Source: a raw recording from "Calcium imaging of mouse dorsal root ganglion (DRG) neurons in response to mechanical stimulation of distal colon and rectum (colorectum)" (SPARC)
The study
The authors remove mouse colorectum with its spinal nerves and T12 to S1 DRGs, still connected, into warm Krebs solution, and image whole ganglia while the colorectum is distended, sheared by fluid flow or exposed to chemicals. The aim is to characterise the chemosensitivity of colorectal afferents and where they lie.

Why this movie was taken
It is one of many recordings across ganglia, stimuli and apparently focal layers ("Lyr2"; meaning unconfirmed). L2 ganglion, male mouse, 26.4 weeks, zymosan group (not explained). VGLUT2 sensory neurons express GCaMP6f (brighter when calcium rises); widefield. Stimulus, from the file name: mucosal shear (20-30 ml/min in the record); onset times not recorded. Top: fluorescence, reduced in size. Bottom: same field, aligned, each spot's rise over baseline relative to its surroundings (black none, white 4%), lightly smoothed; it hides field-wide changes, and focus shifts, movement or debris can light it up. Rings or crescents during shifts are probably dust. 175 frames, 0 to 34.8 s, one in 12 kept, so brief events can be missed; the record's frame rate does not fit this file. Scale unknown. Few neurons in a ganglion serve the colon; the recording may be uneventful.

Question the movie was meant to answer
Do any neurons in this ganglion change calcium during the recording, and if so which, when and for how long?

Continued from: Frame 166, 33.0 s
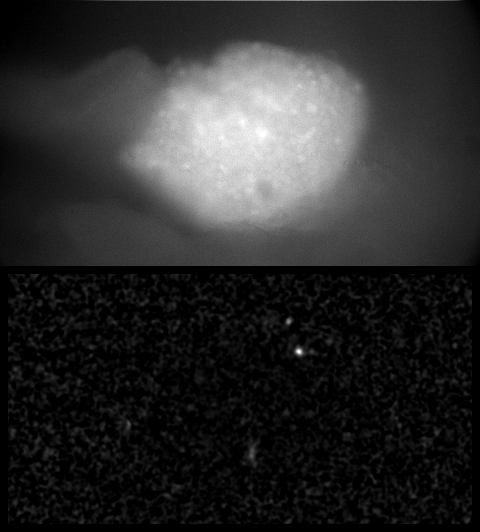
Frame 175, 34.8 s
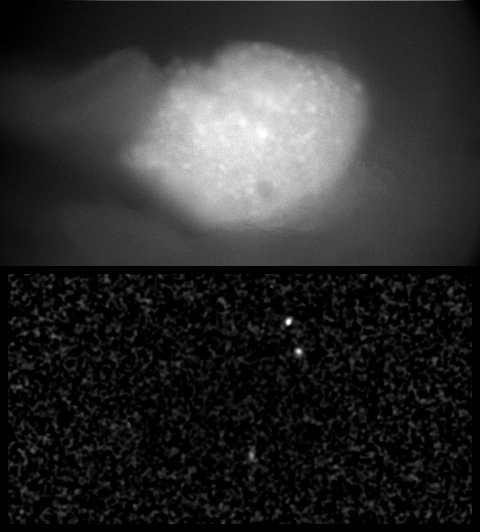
The margin neuron fires again as the recording ends, so its earlier quieting was a pause rather than lasting adaptation. Its calcium stays low to 33.6 s, jumps by 34.0 s and is 3 to 4% above rest at 34.8 s, about half its earlier peak, as a new spike burst would produce. A small flare at the nerve-side tip coincides with the jump but is gone by 34.4 s while the soma stays bright, so motion is unlikely.

The deeper neuron remains raised, over 13 s after its rise began. It looks dimmer at 34.8 s, perhaps from slower firing, but this is a single, noisier frame.

Overall, two neurons in the half away from the nerve show sustained activity: the margin cell from 15.4 to about 29.5 s, after weak bursts near 12.4 and 14.4 s, and again from 34 s, and the deeper cell from about 21 s to the end. The first neuron fires at 5.0 to 7.5 s and in weaker bursts between 18 and 24.5 s, and the second neuron, on the dark spot's side, near 10 s and weakly from 14 to 21 s. Most somata stay quiet, and without stimulus timing, shear responses cannot be separated from spontaneous firing.

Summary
In this L2 ganglion, spikes from the periphery can invade sensory somata, open voltage-gated calcium channels and brighten GCaMP6f; pumps and stores then lower calcium. Most VGLUT2 neurons showed no detectable change, but four did. A first neuron, in the nerve-side half, rose from 5.0 s, peaked near 6.2 s at about 5% and was back near rest by 7.8 s; it then gave four weaker transients near 18.4, 20.6, 22.4 and 23.8 s. A second, on the dark spot's side of the other half, rose about 2% from 9.4 to 11.2 s and was weakly raised from 14 to 21 s, most at 19.8 s. A neuron near the margin fired weak bursts near 12.4 and 14.4 s, jumped at 15.4 s to a plateau of 6 to 8%, declined from 26.4 to about 29.5 s, partly recovered at 30.4 s and rose again from 34.0 s to about half its peak. A deeper neighbour rose from 21.0 s and held about 3.5% to the end. Such plateaus probably reflect continued spiking, with calcium entry balancing clearance. Changing signals at the dark spot and nerve-side tip come from small local shifts there; the ganglion itself stayed still.

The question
Yes. Two neurons change calcium unmistakably and for long: the margin cell for about 14 s and again from 34.0 s, and the deeper cell for nearly 14 s with its end unseen. The first neuron's transient at 5.0 to 7.5 s is also clear, and its later bursts and the second neuron's two episodes are smaller but stand above the flicker in one fixed place. A diffuse 1% rise from about 3 to 9 s, farther toward the edge, remains unresolved. Without stimulus timing, neither a shear response nor colonic origin is established. In a distension recording of the same layer, none of these four somata rose while others did. In a similar preparation, mucosal afferents answer shear but not distension (PMC6513768), so that class would fit; but a shear recording of the other layer lit yet another set of cells, and changing sets are also what sporadic spontaneous firing would give.

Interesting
1. The two most active neurons lie close together and start nearly 6 s apart. They could share a receptive region, or one could influence the other; in mouse colitis, coupling between satellite glia rises and direct neuron-neuron coupling was found in 12% of neurons against 0.7% in controls (PMC4602093). Their separate declines suggest independence, and chance is equally plausible. Local probing of the colon, then gap-junction block, would test this.

2. Firing patterns differ: the margin neuron goes from weak bursts to a plateau, pause and restart, the deeper one holds steadily, and the first gives bursts every 1.5 to 2 s between 18 and 24 s. This could mean different afferent classes, growing excitability perhaps related to zymosan, or irregular spontaneous discharge. I am sure of the plateaus, less so of the spike rates behind them. Repeated flow steps with no-flow controls, spike recording and untreated mice would help.

3. The dark spot and the tip's dark mark shift to and fro over tissue that does not move, and the same two sites flicker in other recordings of this ganglion. Material lying over the ganglion and stirred by perfusion is my guess. Colon contractions pulling the nerve are less likely, because the ganglion stays put; in the similar preparation the bath also held nifedipine (PMC6513768), which should quiet gut muscle. The calcium changes do not follow these shifts. Stopping perfusion or rinsing the surface would test this.

